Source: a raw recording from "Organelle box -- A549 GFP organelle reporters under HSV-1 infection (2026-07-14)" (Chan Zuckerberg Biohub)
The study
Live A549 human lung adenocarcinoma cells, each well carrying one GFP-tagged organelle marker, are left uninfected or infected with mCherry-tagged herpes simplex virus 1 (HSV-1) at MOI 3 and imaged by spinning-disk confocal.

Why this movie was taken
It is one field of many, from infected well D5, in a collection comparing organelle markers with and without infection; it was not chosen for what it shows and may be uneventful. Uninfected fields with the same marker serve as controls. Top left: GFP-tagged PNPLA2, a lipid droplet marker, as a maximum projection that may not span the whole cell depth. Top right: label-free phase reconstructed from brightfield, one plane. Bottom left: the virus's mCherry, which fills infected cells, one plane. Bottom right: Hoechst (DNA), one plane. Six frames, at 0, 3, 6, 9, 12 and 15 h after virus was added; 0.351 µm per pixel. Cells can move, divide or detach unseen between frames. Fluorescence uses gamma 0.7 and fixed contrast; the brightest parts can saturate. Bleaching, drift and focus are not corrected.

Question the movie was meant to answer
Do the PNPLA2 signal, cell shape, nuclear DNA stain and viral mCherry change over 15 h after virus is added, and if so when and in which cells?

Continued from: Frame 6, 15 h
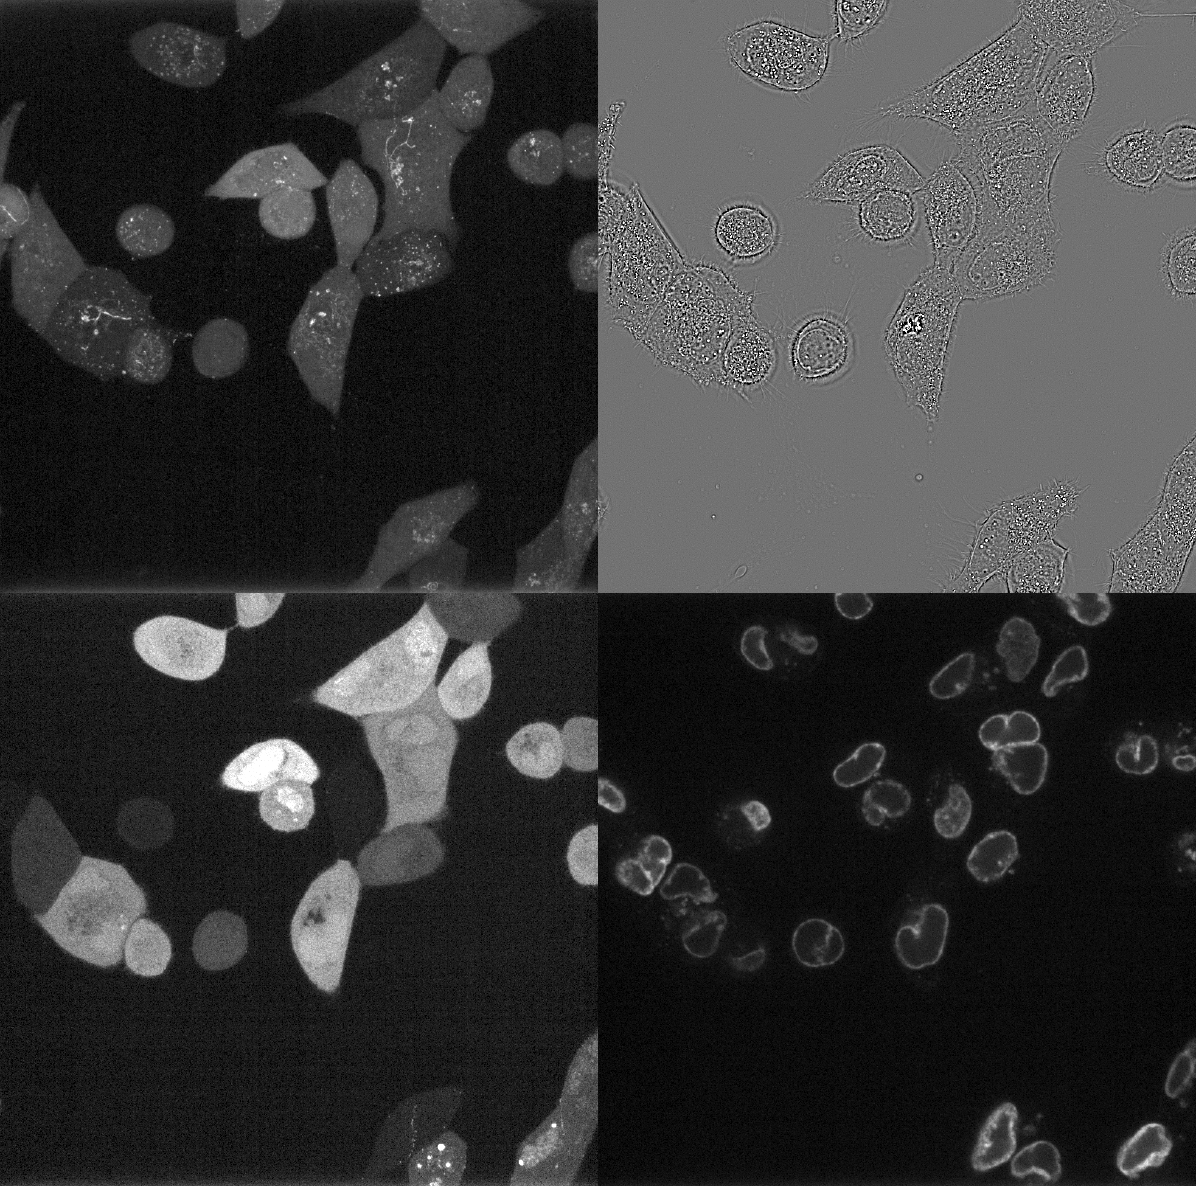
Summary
HSV-1 converts the A549 nucleus into a site for viral replication while the cytoplasm makes viral protein. PNPLA2 reports droplets and its own cytosolic pool. At 0 h the cells are spread, mCherry-negative and rich in puncta. By 3 h contacts loosen and some nuclei have DNA at the rim, with mCherry barely detectable. At 6 h a few cells are positive. By 9 h many are, and hollowed nuclei are common, probably from replication compartments, which in other cells enlarge from about 4 h while pushing chromatin outward [PMC6832731]. From 12 to 15 h leading cells brighten and later ones turn on, through delayed primary infection or possibly spread; onset varied by more than 3 h between cells in other work at high virus dose [PMC5671993]. Some cells round, others stay spread. PNPLA2 shifts between puncta and threads.

The central cell shows a late course in full: it contracts by 6 h, rounds with a partly cleared nucleus at 9 h, turns faintly mCherry-positive with a hollow nucleus at 12 h, and brightens while losing its puncta by 15 h.

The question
Yes for virus, nuclei and shape; only partly for PNPLA2. Viral mCherry is absent at 0 h, barely detectable in one cell at 3 h, clear in a few by 6 h, then rises through 15 h at different times in different cells. Clearly rimmed nuclei go from none of those measured at 0 h to about a fifth at 6 h and more than half at 12–15 h, against none in two uninfected fields. Cell cover falls from about 50% to 30%, while those uninfected fields fill in (to about 80%), so retraction goes with infection. It is uneven: the triangular cell is round by 12 h, the large cell stays spread, and a neighbour of the triangular cell rounds at 9–12 h and re-spreads. PNPLA2 puncta become sparser and the brightest cells dim, but puncta thin by a similar proportion in the uninfected fields and bright cells dim there too, so bleaching or time in culture could account for much of it. Curled PNPLA2 threads also appear in two other infected fields but were not found at 6–15 h in the two uninfected ones, so they may go with infection.

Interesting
1. Hollow nuclei precede detectable mCherry: several at 3 h, and two small rounded cells (the compact small cell and the central cell) with rimmed or partly cleared nuclei at 9 h that turn positive by 12 h. Nuclear remodelling may report infection earlier than mCherry does. Fairly confident of the order, less of the cause. Test: stain ICP8 in the same cells and block viral DNA synthesis.

2. PNPLA2 forms curved threads, clearest in the former spindle cell at 9 h and the spread and large cells at 15 h, up to about 27 µm long. These could be aligned droplets, altered membranes or tagged-protein assemblies. The threads are certain and a link with infection is plausible from few fields; their identity is unknown. Test: neutral-lipid dye, ER marker, electron microscopy and more matched uninfected cells.

3. Two probable fused or binucleate cells hold nuclei in different states. The long upper cell, which looks like two cells at 6 h, keeps one hollow and one textured nucleus from 9 to 15 h; in the spread cell one nucleus is hollow and the other textured at 9 h, and both are hollow by 12 h. Nuclei in one cytoplasm might therefore be remodelled independently. Low to moderate confidence, since overlapping cells could mimic it. Test: membrane label, z-stacks, frequent imaging and fusion-defective virus.

